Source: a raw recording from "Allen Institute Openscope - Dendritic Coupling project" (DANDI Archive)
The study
Two depths of a visual cortical area are imaged at once in awake head-fixed mice, free to run on a wheel, to ask whether coupling between apical dendrites and cell bodies of pyramidal neurons depends on how well visual input matches predictions. Mice were habituated to Gabor-patch sequences and natural movies, whose patterns were violated in later sessions.

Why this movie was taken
It is one of many recordings, not chosen for what it shows, and may be uneventful. Male mouse 644972 (Rbp4-Cre;Camk2a-tTA;Ai93, 155 days), lateromedial visual area. Layer 5 pyramidal neurons express GCaMP6f (grey; brighter when calcium rises). Left: nominal depth 30 µm, aimed at apical dendrites. Right: 319 µm, aimed at cell bodies. A bright cell can ghost at the same spot in the other panel (crosstalk). Blank screen 0 to 9.9 s; then regular Gabor sequences without violations to 50.1 s (four 0.3 s images, 0.3 s blank, every 1.5 s). Running speed is 0 cm/s except 1 near 30 to 32.5 s and 2 near 42.5 to 45 s. 160 frames, each averaging 3 raw frames taken at 9.5 Hz (about 0.3 s); motion-corrected and denoised; fixed contrast per panel, gamma 0.7. Scale not recorded; orientation may be rotated or mirrored.

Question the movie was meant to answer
How does calcium signal in each plane behave over time, during the blank screen and the Gabor sequences, and do the two planes vary together?

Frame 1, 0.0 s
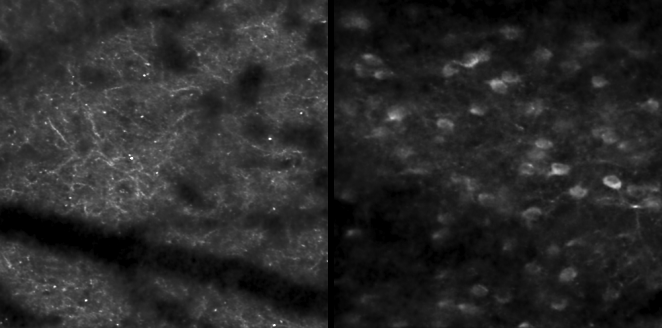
Layer 5 pyramidal neurons, the main output cells of cortex, span two worlds here. Their cell bodies integrate input and fire, while their apical dendrites rise to a tuft just under the pia, where, in other work, long-range feedback axons terminate. Spikes open voltage-gated calcium channels in the soma; back-propagating spikes, NMDA receptors and dendritic calcium spikes can raise calcium in the tuft. GCaMP6f reports both, with decays of several hundred milliseconds, so single spikes blur together. The experiment asks whether the two compartments stay coupled as visual input becomes predictable, here with regular Gabor sequences after a blank screen.

In the superficial plane, thin branching dendrites and bright puncta (perhaps spines, varicosities or branches cut end-on) form a dense mesh, interrupted by a broad, unlabelled band, most likely a surface blood vessel. In the deep plane, scattered somata sit in dim neuropil; several are rings because GCaMP fills the cytoplasm but is largely excluded from the nucleus.

The mouse is still and facing a blank screen, so any activity now would be spontaneous. A few somata and one short process outshine their neighbours, but a single frame cannot separate elevated calcium from strong GCaMP expression, nor pair a given tuft with its soma.

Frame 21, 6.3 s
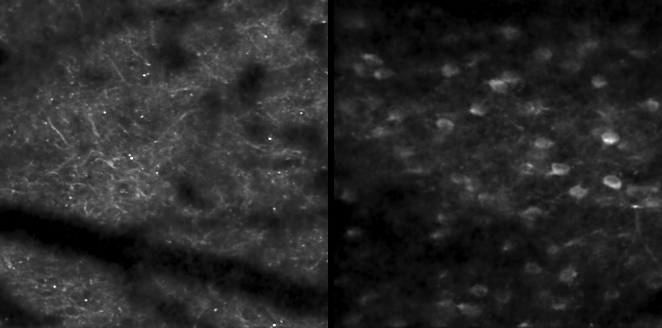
Individual layer 5 neurons fire largely in turn while the mouse sits still before a blank screen, so this activity is not driven by the Gabor images. Two cells bright at the start, one of them elongated, fade within about 1 to 2 s, as calcium is cleared. A soma near the edge of the deep plane flares at 0.9 s and is dim again by 2.2 s, and a hazy soma lying between steadier neighbours flares just after it, at 1.3 s; both events are probably brief bursts. Another soma, barely visible at first, edges up from about 3 s, jumps between 4.1 and 4.7 s, peaks at 4.7 to 5.0 s, dips and brightens again now. A slow foot followed by two steep peaks suggests a few scattered spikes and then repeated bursts.

The neighbouring ring-shaped somata and the short bright process stay nearly constant, which favours strong resting fluorescence over firing.

In the superficial plane, one short dendritic segment lights up at 0.9 s, then fades, while the mesh stays steady. The segment coincides with the edge soma's flare, but one coincidence cannot show they belong to the same neuron. The larger somatic rise at 4 to 5 s has no obvious tuft counterpart, although that cell's tuft may lie outside the field.

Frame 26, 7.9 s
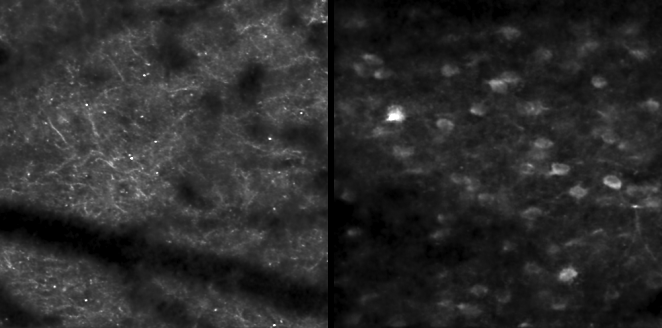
Spontaneous firing passes to different layer 5 neurons while the mouse stays still before the blank screen. The soma that had burst repeatedly falls sharply by 6.6 s and is near its dim baseline by 6.9 s, as its firing stops and calcium is cleared within about half a second.

A previously faint soma in the deep plane then starts to brighten at 7.2 s and by 7.6 s outshines every other cell, staying there at 7.9 s. So steep a rise suggests a high-frequency burst, though fluorescence cannot give a spike count. A second, distant soma brightens more modestly from 7.6 s. Most neighbours barely change, arguing against a population-wide wave.

In the superficial plane, a few scattered puncta appear around 7.6 s while the mesh holds steady. One lies directly over the bright soma and follows its time course, so it is probably that cell's ghost. Others, including a faint spot some distance away, do not match any flaring soma's position. These could be tuft branches of the bright neuron invaded by its spikes, but timing alone cannot establish that.

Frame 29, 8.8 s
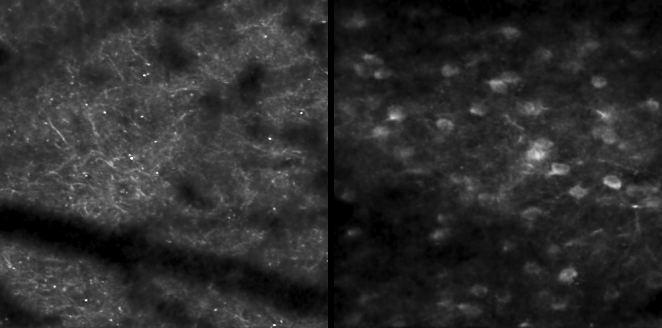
Spontaneous activity now involves several layer 5 neurons at once, still before a blank screen with the mouse stationary. The soma that dominated at 7.9 s fades steadily to a modest glow by 8.8 s, as its firing stops or slows and calcium is cleared. As it falls, the hazy soma that had flared at 1.3 s, touching a steadier neighbour, begins to brighten at 8.5 s and flares more strongly at 8.8 s. Thin processes and hazy neuropil around it brighten too, probably partly its own basal or oblique dendrites filling with calcium, though out-of-focus cells could contribute.

A short, streak-like process farther away and a small soma beside the fading cell also brighten at 8.8 s. This hints at shared input to a small group, while the ring-shaped cells stay constant.

In the superficial plane, a short branch brightens briefly, strongest at 8.2 s, before the new somatic flare, but no comparable tuft-wide rise follows by 8.8 s. The faint distant spot that appeared with the earlier soma fades in step with it, so it may still be part of that neuron's tuft, whereas many other puncta persist and look unrelated.

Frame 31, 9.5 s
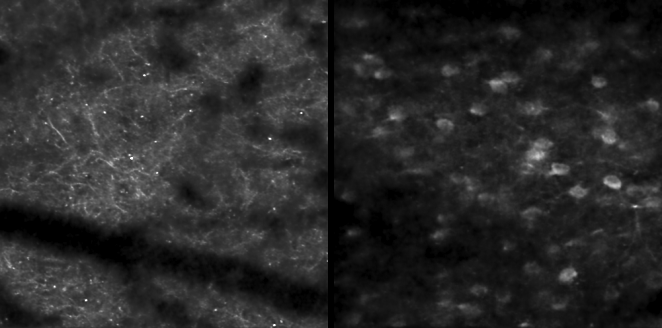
The cluster of spontaneous activity is dying away while the mouse still sits before the blank screen. The soma that flared at 8.8 s holds its brightness at 9.1 s, then dims by 9.5 s, as expected if its firing slows and pumps and buffers clear calcium. The thin process beside it and the haze around it fade too, so much of that glow was a calcium transient rather than fixed GCaMP expression; the shared timing fits this neuron's own dendrites or co-active neighbours. The distant streak-like process also fades, while the soma next to it grows a little more distinct.

A separate soma, far from this group, brightens at 9.1 s and is nearly back to its earlier level by 9.5 s, probably a brief burst.

The superficial mesh barely changes apart from one punctum that stands out at 9.5 s. Somatic activity thus rises and falls without an obvious field-wide tuft response, though many imaged dendrites may belong to cell bodies outside the deep plane.

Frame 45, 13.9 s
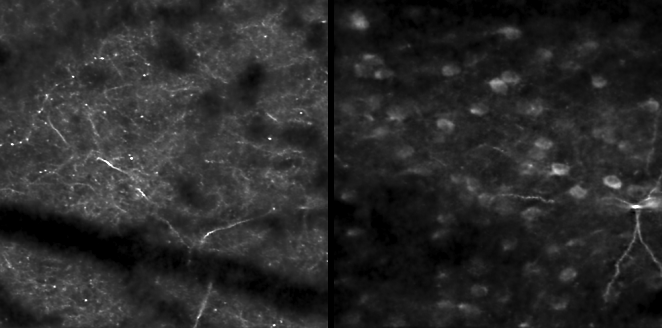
As the regular Gabor sequences begin at 9.9 s, one neuron's branched arbor fills with calcium in two stages while most cells stay quiet. Its processes become slightly clearer at about 11 s, hold that level for some 2 s, then brighten sharply from 13.6 to 13.9 s, including a fork and side arms radiating from the short bright process. That process, which I had read as strong resting fluorescence, is therefore part of an active arbor. Such a course fits weak firing followed by a burst, spanning more than one sequence, rather than a response to one image.

In the superficial plane, branches beside and across the vessel follow the same two stages, so both planes rise together. A beaded string of puncta, perhaps axonal boutons, instead climbs steadily from about 11 s. None of these match the deep arbor's position, so ghosting is unlikely; the branches could be this neuron's distal dendrites or a co-active cell's.

The soma that burst at 7.6 s flares again, just as brightly, at 10.7 to 11.0 s. Because it also fired before the blank screen, stimulus onset need not be the cause. Other events are brief: a separate soma flares at 13.2 s, and superficial segments at 11.7 and 13.2 s. No population-wide response to stimulus onset is evident.

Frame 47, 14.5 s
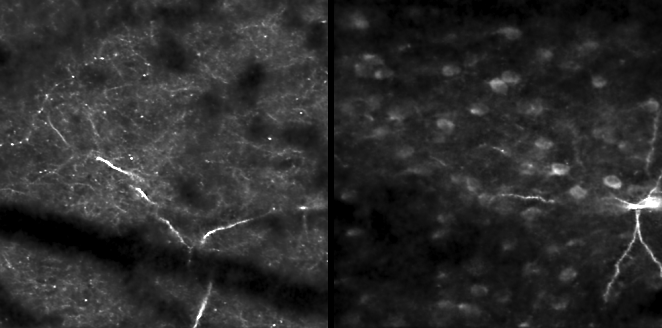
Calcium now surges through the branched arbor at the edge of the deep plane and, over the same 0.6 s, through thick superficial branches, the clearest covariation between the planes so far. The arbor's junction, its forked processes and a broad mass beside it, possibly a soma, brighten at 14.2 s and again by 14.5 s. Following the sharp rise that began at 13.6 to 13.9 s, this suggests that firing keeps intensifying.

The superficial branches on both sides of the vessel strengthen in step, and the one running toward it fills in as a continuous line. They could be this neuron's apical dendrites, raised by back-propagating spikes or dendritic calcium spikes, but shared input to separate cells would look alike at this frame rate.

One superficial spot lies exactly over the deep junction, so it is probably crosstalk; the branches do not match the arbor. The beaded string stays steady, weakening its link to this event. Most somata barely change, so a population-wide Gabor response is still not evident.

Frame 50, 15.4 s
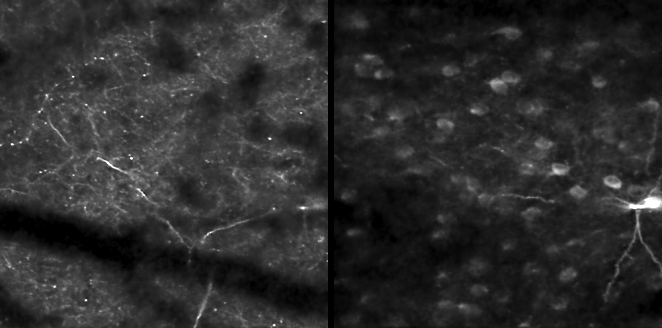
The surge is ending, and calcium clears from the dendrites in both planes together while the presumed cell body stays loaded. The forked processes and side arms of the deep arbor dim steadily from 14.8 s. The superficial branches on both sides of the vessel fade over the same 0.9 s, so the two planes now share a fall as well as a rise. That strengthens the case for one neuron or tightly co-active cells, though it still does not trace a connection.

The mass at the junction instead becomes brighter and more compact, favouring a soma. Thin dendrites have more membrane per volume, so pumps usually empty them faster; continued firing could also sustain the soma, and display saturation may hide the start of its decline.

The superficial spot over the junction persists while the branches fade, as crosstalk from the soma would. A separate thin deep process dims in step and may belong to the same arbor. Ring-shaped somata and the beaded string hold steady.

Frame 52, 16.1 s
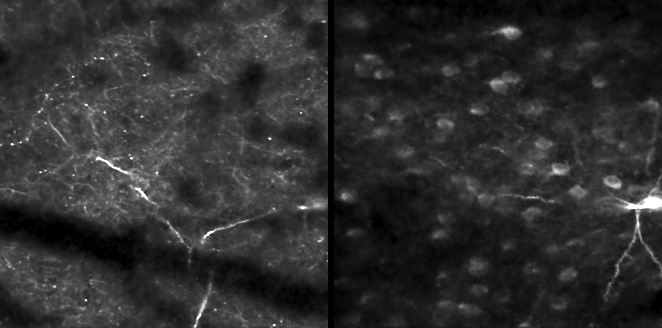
The active neuron, or tightly co-active group, appears to fire again before its calcium has cleared, so my reading at 15.4 s that the surge was ending was premature. The superficial branches begin to strengthen at 15.8 s and are clearly brighter by 16.1 s on both sides of the vessel, while the deep forked processes recover about half of what they had lost. This second shared rise adds to the case for coupling between the planes. It starts about 1.9 s after the first, longer than the 1.5 s sequence period, so the two surges fall at different points of the sequence and do not suggest visual locking.

Other dendrites behave independently. A small group of superficial branches brightens at 15.8 s, when the deep arbor has barely changed, and fades by 16.1 s, suggesting a brief transient in another cell's tuft or a local dendritic event.

In the deep plane, an elongated soma and a small distant one brighten at 16.1 s, while most somata hold steady.

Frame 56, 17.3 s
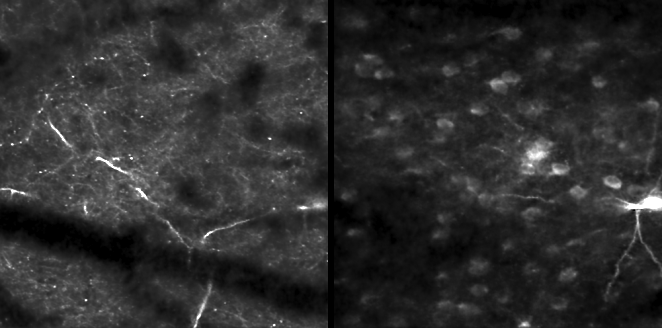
A second layer 5 neuron now fires hard, and a separate set of superficial branches lights up with it, giving another shared rise between the planes. In the deep plane, the hazy soma that had flared at 1.3 and 8.8 to 9.1 s brightens at 17.0 s and flares by 17.3 s, while a thin process nearby becomes clearer, probably one of its own dendrites. From 17.0 s, a superficial branch beside the beaded string, another along the vessel and a short segment between them brighten too. They do not match the soma's position, so crosstalk is unlikely.

Yet these branches stayed dark when this soma was nearly as bright at 9.1 s. They could be its tuft, recruited only when spikes or tuft input are strong enough; in other work, about 40% of layer 5 somatic events attenuate before the tuft [PMC6974354]. Alternatively they belong to another cell sharing its input this time.

The earlier arbor and its superficial partners strengthen slightly to 16.4 s, then begin to fall, the deep forks losing over a third of their rise by 17.3 s while the branches still glow. The two groups therefore vary independently, which argues against a field-wide artefact or arousal signal.

Elsewhere, the elongated soma dims, another soma brightens briefly around 16.4 s, and most cells stay steady.

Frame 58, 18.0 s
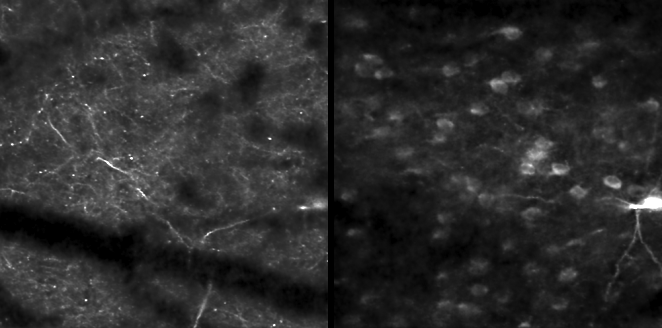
The second neuron's burst is over, and calcium falls in its soma and in the tuft branches that lit up with it, so these two compartments now share a decline as well as a rise. The branch along the vessel and the short segment dim sharply by 17.6 s, and the one beside the beaded string fades too, while the hazy soma is clearly dimmer only by 18.0 s. Faster clearance from thin dendrites would explain that lag, but separate cells with shared input would also fit.

A small ring-shaped soma touching this cell brightens at 17.6 s and then dims. Because it rises as its neighbour falls, it probably fires its own brief burst rather than picking up stray light.

The first arbor's superficial branches also weaken on both sides of the vessel, and its deep forks dim modestly. Its presumed soma stays too bright for the display to show a decline, and the superficial crosstalk spot persists with it. Most other somata hold steady.

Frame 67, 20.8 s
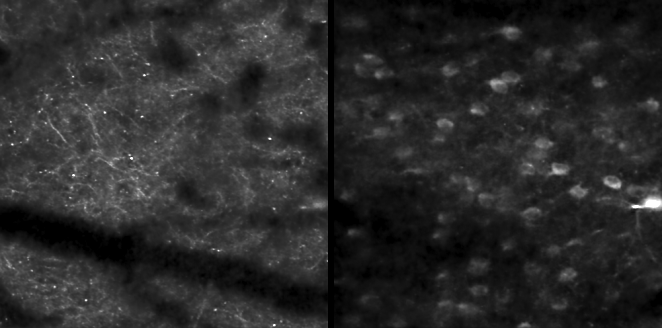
The first neuron, or co-active group, now winds down, and calcium drains from thin processes in both planes together. After a brief pause near 18.3 s, the deep forks and the superficial branches keep fading side by side; by 20.8 s only a faint stub of the fork remains and the branches flanking the vessel have largely sunk into the mesh. This slow shared decline suggests that firing tapers off while pumps clear a large calcium load. The presumed soma still saturates the display, but the superficial crosstalk spot over it begins to dim, suggesting that its calcium is falling too, later than in the dendrites. Gabor sequences continue without another surge, further evidence against visual locking.

The second neuron's soma returns close to its dim baseline. The beaded string, steady until now, also weakens, so its activity may simply follow a slower course.

The elongated soma flares at 18.3 s and again around 19.9 to 20.2 s. A short superficial segment, well away from its ghost position, brightens faintly with it both times, as does a process at the field's corner, so these may be parts of its tuft. A distant soma that followed the elongated cell at 16.4 s brightens near 19.5 to 19.9 s too, hinting that the two share input.

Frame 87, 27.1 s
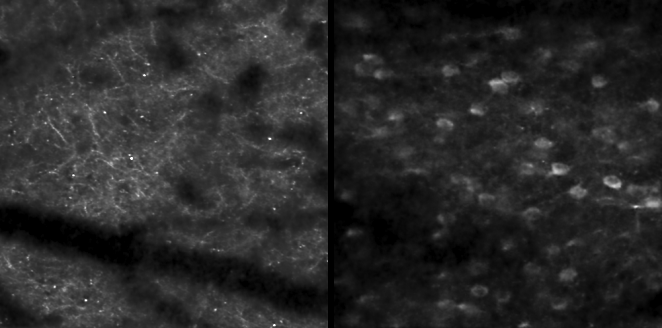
The strongly active neuron at the edge of the deep plane keeps unloading calcium, and no comparable burst replaces it. Its presumed soma still saturates the display at 21.7 s, then shrinks and dims through 24.9 s to a modest glow by 27.1 s. This confirms the fall suggested by the crosstalk spot, which has also faded. A decline over about 6 s is far slower than GCaMP6f's decay, so firing probably tapered off rather than stopped, though a heavy calcium load could slow clearance too. The superficial branches that rose with it stay sunk in the mesh, but so do its own deep forks, so the lag separates soma from thin dendrites rather than deep from superficial plane.

The elongated soma and its distant companion brighten together again at 21.7 to 22.1 s, and more weakly near 25 s.

At 24.6 to 24.9 s, a row of superficial puncta and other puncta far across the field flash together, as does a tiny deep punctum with no superficial signal above it; all fade by 26.2 s. Such matched timing in small, widely spaced, beaded spots suggests boutons of one axon passing through both planes.

Most ring-shaped somata hold steady as several Gabor sequences pass, so predictable images still evoke no obvious population-wide response.

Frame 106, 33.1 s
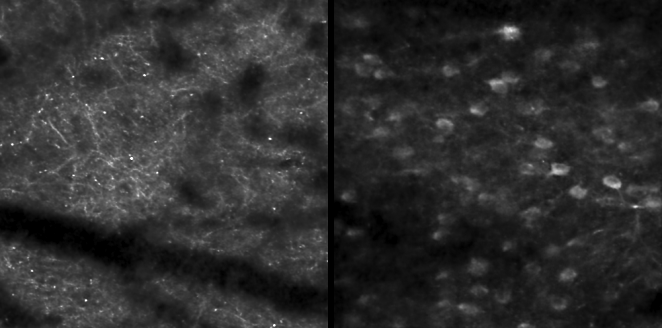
Brief bursts continue, the strongest of them shared between the elongated soma and its putative superficial partner. At 28.0 to 28.4 s this soma flares along with a streak-like process leading from it, probably its own dendrite, while its usual companion and another distant soma also brighten; all have dimmed by about 29 s. The short superficial segment that brightened faintly with the elongated cell before now lights up strongly at 28.0 s, and both rise again at 31.8 and 33.1 s. So consistent a pairing, away from the ghost position, makes it likely that the segment is that neuron's tuft or a closely co-driven cell's. Another soma is bright only from 32.1 to 32.5 s.

Other superficial events have no obvious somatic partner: small spots at 28.7 and 29.0 s and several scattered segments at 30.3 s. These could be local dendritic events or tufts of cells outside the deep field. The same rows of puncta that flashed at 24.6 s brighten together again at 30.6 to 31.2 s, as expected of one axon firing again, and the older beaded string also brightens from about 29 s.

The once-saturated mass dims further, while a thin process again links a ring-shaped soma to the bright junction beside it. That makes the arbor's parent cell less certain.

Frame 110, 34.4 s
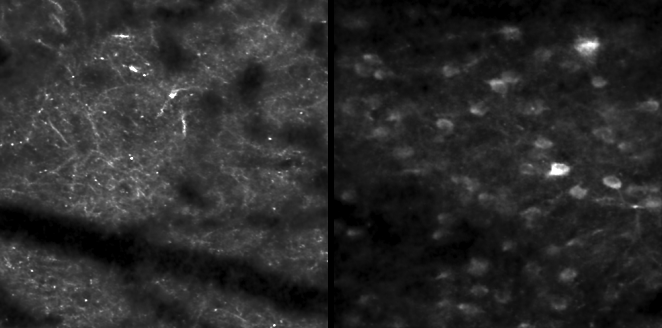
Two layer 5 neurons now burst almost together while several superficial branches fill with calcium, the clearest shared rise since the second neuron's burst at 17.3 s. A dim, hazy soma begins to brighten at 34.0 s, along with a few superficial segments, and all flare by 34.4 s. A distant ring-shaped soma stays steady through 34.0 s, then saturates within one frame, so its steady resting glow did not mean it was unable to fire.

The superficial branches match neither soma's position, which argues against ghosting. Those rising at 34.0 s fit the hazy neuron better in timing; another group appearing at 34.4 s could belong to either cell, or to tufts sharing their input. The mouse is still, and a Gabor sequence should have started just beforehand, but one coincidence does not show a visual response.

Separately, the same small group of separated superficial branches that flashed at 15.8 s flashes together again at 33.7 s, once more without an obvious somatic partner; that repeat suggests they are branches of one tuft whose soma lies outside the deep field. The elongated soma active at 33.1 s fades as its calcium clears.

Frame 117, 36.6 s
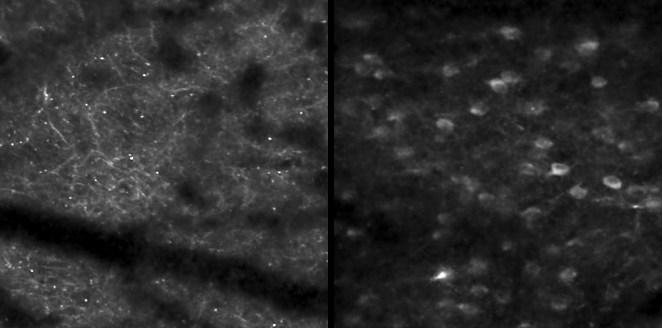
The paired burst ends, and calcium drains from the two somata and the superficial branches together, so the planes share a fall as well as a rise. Both hold through 34.7 s; by 35.0 s most of the branches have faded sharply. The ring-shaped cell also dims, its dark nucleus showing again, while the hazy soma stays bright and declines more gradually to about 36.2 s. The branches' quick fall fits faster clearance from thin dendrites, but because both groups fade together it does not reveal which soma, if either, owns them. The next Gabor sequence, due near 35.4 s, brings no repeat of this burst, which weakens a simple visual trigger.

A small soma brightens briefly at 35.0 s, and a few superficial puncta flash at 35.9 to 36.2 s without an obvious somatic partner. At 36.6 s another small, previously inconspicuous deep soma flares abruptly as a short superficial segment lights up. Their positions differ, so ghosting is unlikely, but one shared frame cannot show that they belong to the same neuron.

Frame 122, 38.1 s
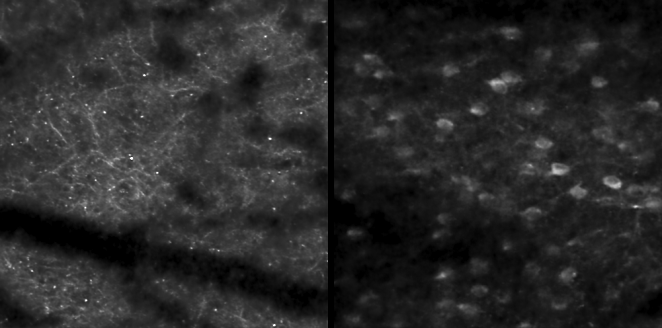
The small neuron's burst peaks and ends, and its calcium clears within about 1.2 s. The soma is brightest at 36.9 s, when a short tapering process at one end, probably the base of a dendrite, fills too. It dims clearly by 37.2 s and is only a faint glow by 38.1 s. This course fits a short volley of spikes followed by extrusion, buffering and GCaMP6f's own decay, unlike the edge neuron's long unloading, which suggested continued firing.

The superficial segment that lit up at 36.6 s is already weaker at 36.9 s, while the soma still brightens, and has sunk into the mesh by 37.2 s. An early fall could reflect fast clearance from a thin branch of this cell, but a local event in another tuft fits equally well.

The flare was under way before the sequence due near 36.9 s, so that sequence's onset probably did not trigger it. The elongated soma and its distant companion also brighten modestly together at 36.6 to 36.9 s, another sign of shared drive to that pair. Most other somata and most of the superficial mesh hold steady.

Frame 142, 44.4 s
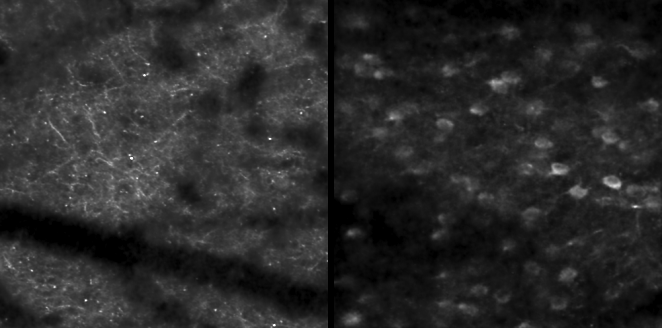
Layer 5 neurons keep bursting in turn, several of them brighten close together around 42.5 to 43.5 s, and one tuft branch becomes active after the brightest somatic burst has largely faded. At 40.3 s, three separated somata are elevated. One beside a dark, poorly labelled region flares and is much dimmer by 41.3 s. The other two are the elongated cell and its distant companion, which fires with it again; the elongated cell bursts at 40.0 and 41.3 s, then fades.

Beyond the superficial vessel, the spot that flashed at 28.7 s lights up at 41.3 s and extends into a branched segment by 42.2 s, which is gone by 43.5 s. It has no consistent somatic partner, so it could be a local dendritic event, or part of a tuft whose soma lies outside the deep field.

A soma near the steady rings bursts at 41.6 to 42.2 s, before the slow run, and again at 43.5 s. Between 42.5 and 43.5 s, early in the run, a few other scattered somata brighten, including two near opposite corners of the deep plane. Arousal could contribute, but similar clusters occurred while the mouse was still, near 28 s, and most cells do not change, so any effect of running is weak here.

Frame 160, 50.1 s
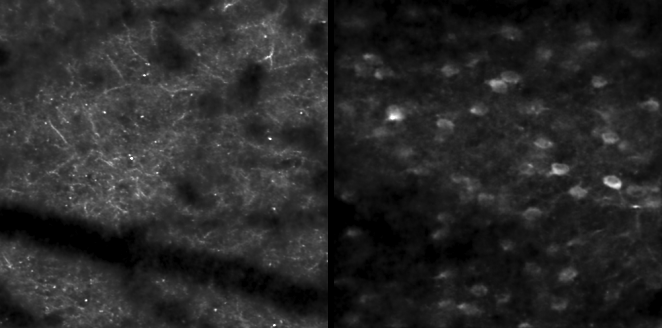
Individual layer 5 neurons keep bursting in turn through the last Gabor sequences, with one more brief event shared between the planes. A star-shaped soma beside the steady rings, quiet until now, flares at 45.4 s, its dendrite bases filling too, and is dim by 46.0 s. At 45.7 s several well-separated superficial branches light up together and are gone by 46.3 s. A soma with a tapering process at the plane's edge jumps in that same frame and peaks at 46.0 s, so it fits the branches better than the star-shaped cell, which is already falling. Ghosting is unlikely, but one event cannot show ownership.

The small neuron that burst at 36.9 s fires again at 47.6 to 47.9 s without the superficial segment seen then, which weakens that pairing. The soma that flared at 7.6 and 10.7 s bursts near 46.6, 48.2 and 49.5 to 49.8 s. The branched segment beyond the vessel lights up again at 48.5 to 48.8 s, and forked superficial branches appear elsewhere at 50.1 s, as that soma dims.

One steady ring saturates at 48.8 to 49.2 s and is nearly back to its usual glow by 50.1 s. A thin process from it toward the bright junction stands out, probably its own neurite. The junction and forked arbor do not refill, which weakens this ring as the arbor's parent. Most cells still show no common response to the images.

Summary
Layer 5 pyramidal neurons admit calcium when they spike, and their tufts can gain calcium from back-propagating spikes, NMDA receptors or dendritic calcium spikes. GCaMP6f reports the sum. Facing the blank screen (0 to 9.9 s), somata already flared singly or in small groups. After the Gabor sequences began, a forked arbor at the edge of the deep plane rose slightly near 11 s, then sharply from 13.6 s. It surged to 14.5 s and again by 16.4 s, as thick superficial branches flanking the vessel brightened and faded with it. Thin processes in both planes emptied by 20.8 s, while the presumed soma dimmed only by 27.1 s. A second neuron burst at 17.0 to 18.0 s with its own set of superficial branches, two somata burst with several branches at 34.0 to 34.7 s, and an edge soma with others at 45.7 s. From 16 to 41 s an elongated soma and a distant companion burst repeatedly, often together. Otherwise brief bursts passed from cell to cell through 50.1 s, with most neurons steady.

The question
The movie answers this partly. Both planes keep sparse transients over a steady background, without a step at Gabor onset or a common response repeating every 1.5 s, even though a small population response would have been detectable. Calcium varies together during selected events: 13.6 to 20.8 s (deep forks and superficial branches nearly identical in time course), 17.0 to 18.0 s, 34.0 to 36.2 s and 45.7 s. The elongated soma and one short superficial segment covary repeatedly, most clearly at 28.0 and 31.8 s. Coupling is not constant: the second neuron was nearly as bright at 9.1 s without its branches, and some branches light up alone. Faint backgrounds of the two planes also rise and fall together, but the unlabelled vessel shares this, as do other recordings, so it does not show dendritic coupling. Branch positions mostly exclude crosstalk, but no branch can be traced to its soma, so shared input remains possible. Without violations, the movie cannot test whether prediction changes coupling.

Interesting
1. The edge neuron stays loaded for over 10 s, and its presumed tuft empties before its soma. Its deep forks empty as early as the tuft, so the lag is between soma and thin dendrites. Faster dendritic clearance fits, since calcium events rise and decay more slowly in the soma in other work [PMC6974354], with prolonged firing or a heavy calcium load adding to it. The prolonged event is clear; ownership is unproven. Pair unsaturated imaging with patch recording and a dye fill.

2. A beaded superficial string climbs from 11 s, weakens after 19.5 s, brightens again from about 29 to 36 s and is dark by 45 s, its beads moving together. Other widely spaced puncta flash together at 24.6 and 30.6 to 31.2 s, along with one deep punctum. Each set is probably one axon's boutons; I am fairly confident of that and unsure of the source. Sparse labelling with a synaptic marker and reconstruction would test this.

3. Some superficial segments flash repeatedly without a consistent somatic partner, as at 15.8 and 33.7 s, and at 28.7, 41.9 and 48.8 s. These could be local dendritic events, but in other work only about 1% of tuft events lacked a somatic event [PMC6974354], so parent somata outside the field are more likely. Tracing and imaging one cell at both depths, then blocking NMDA receptors locally, would help.

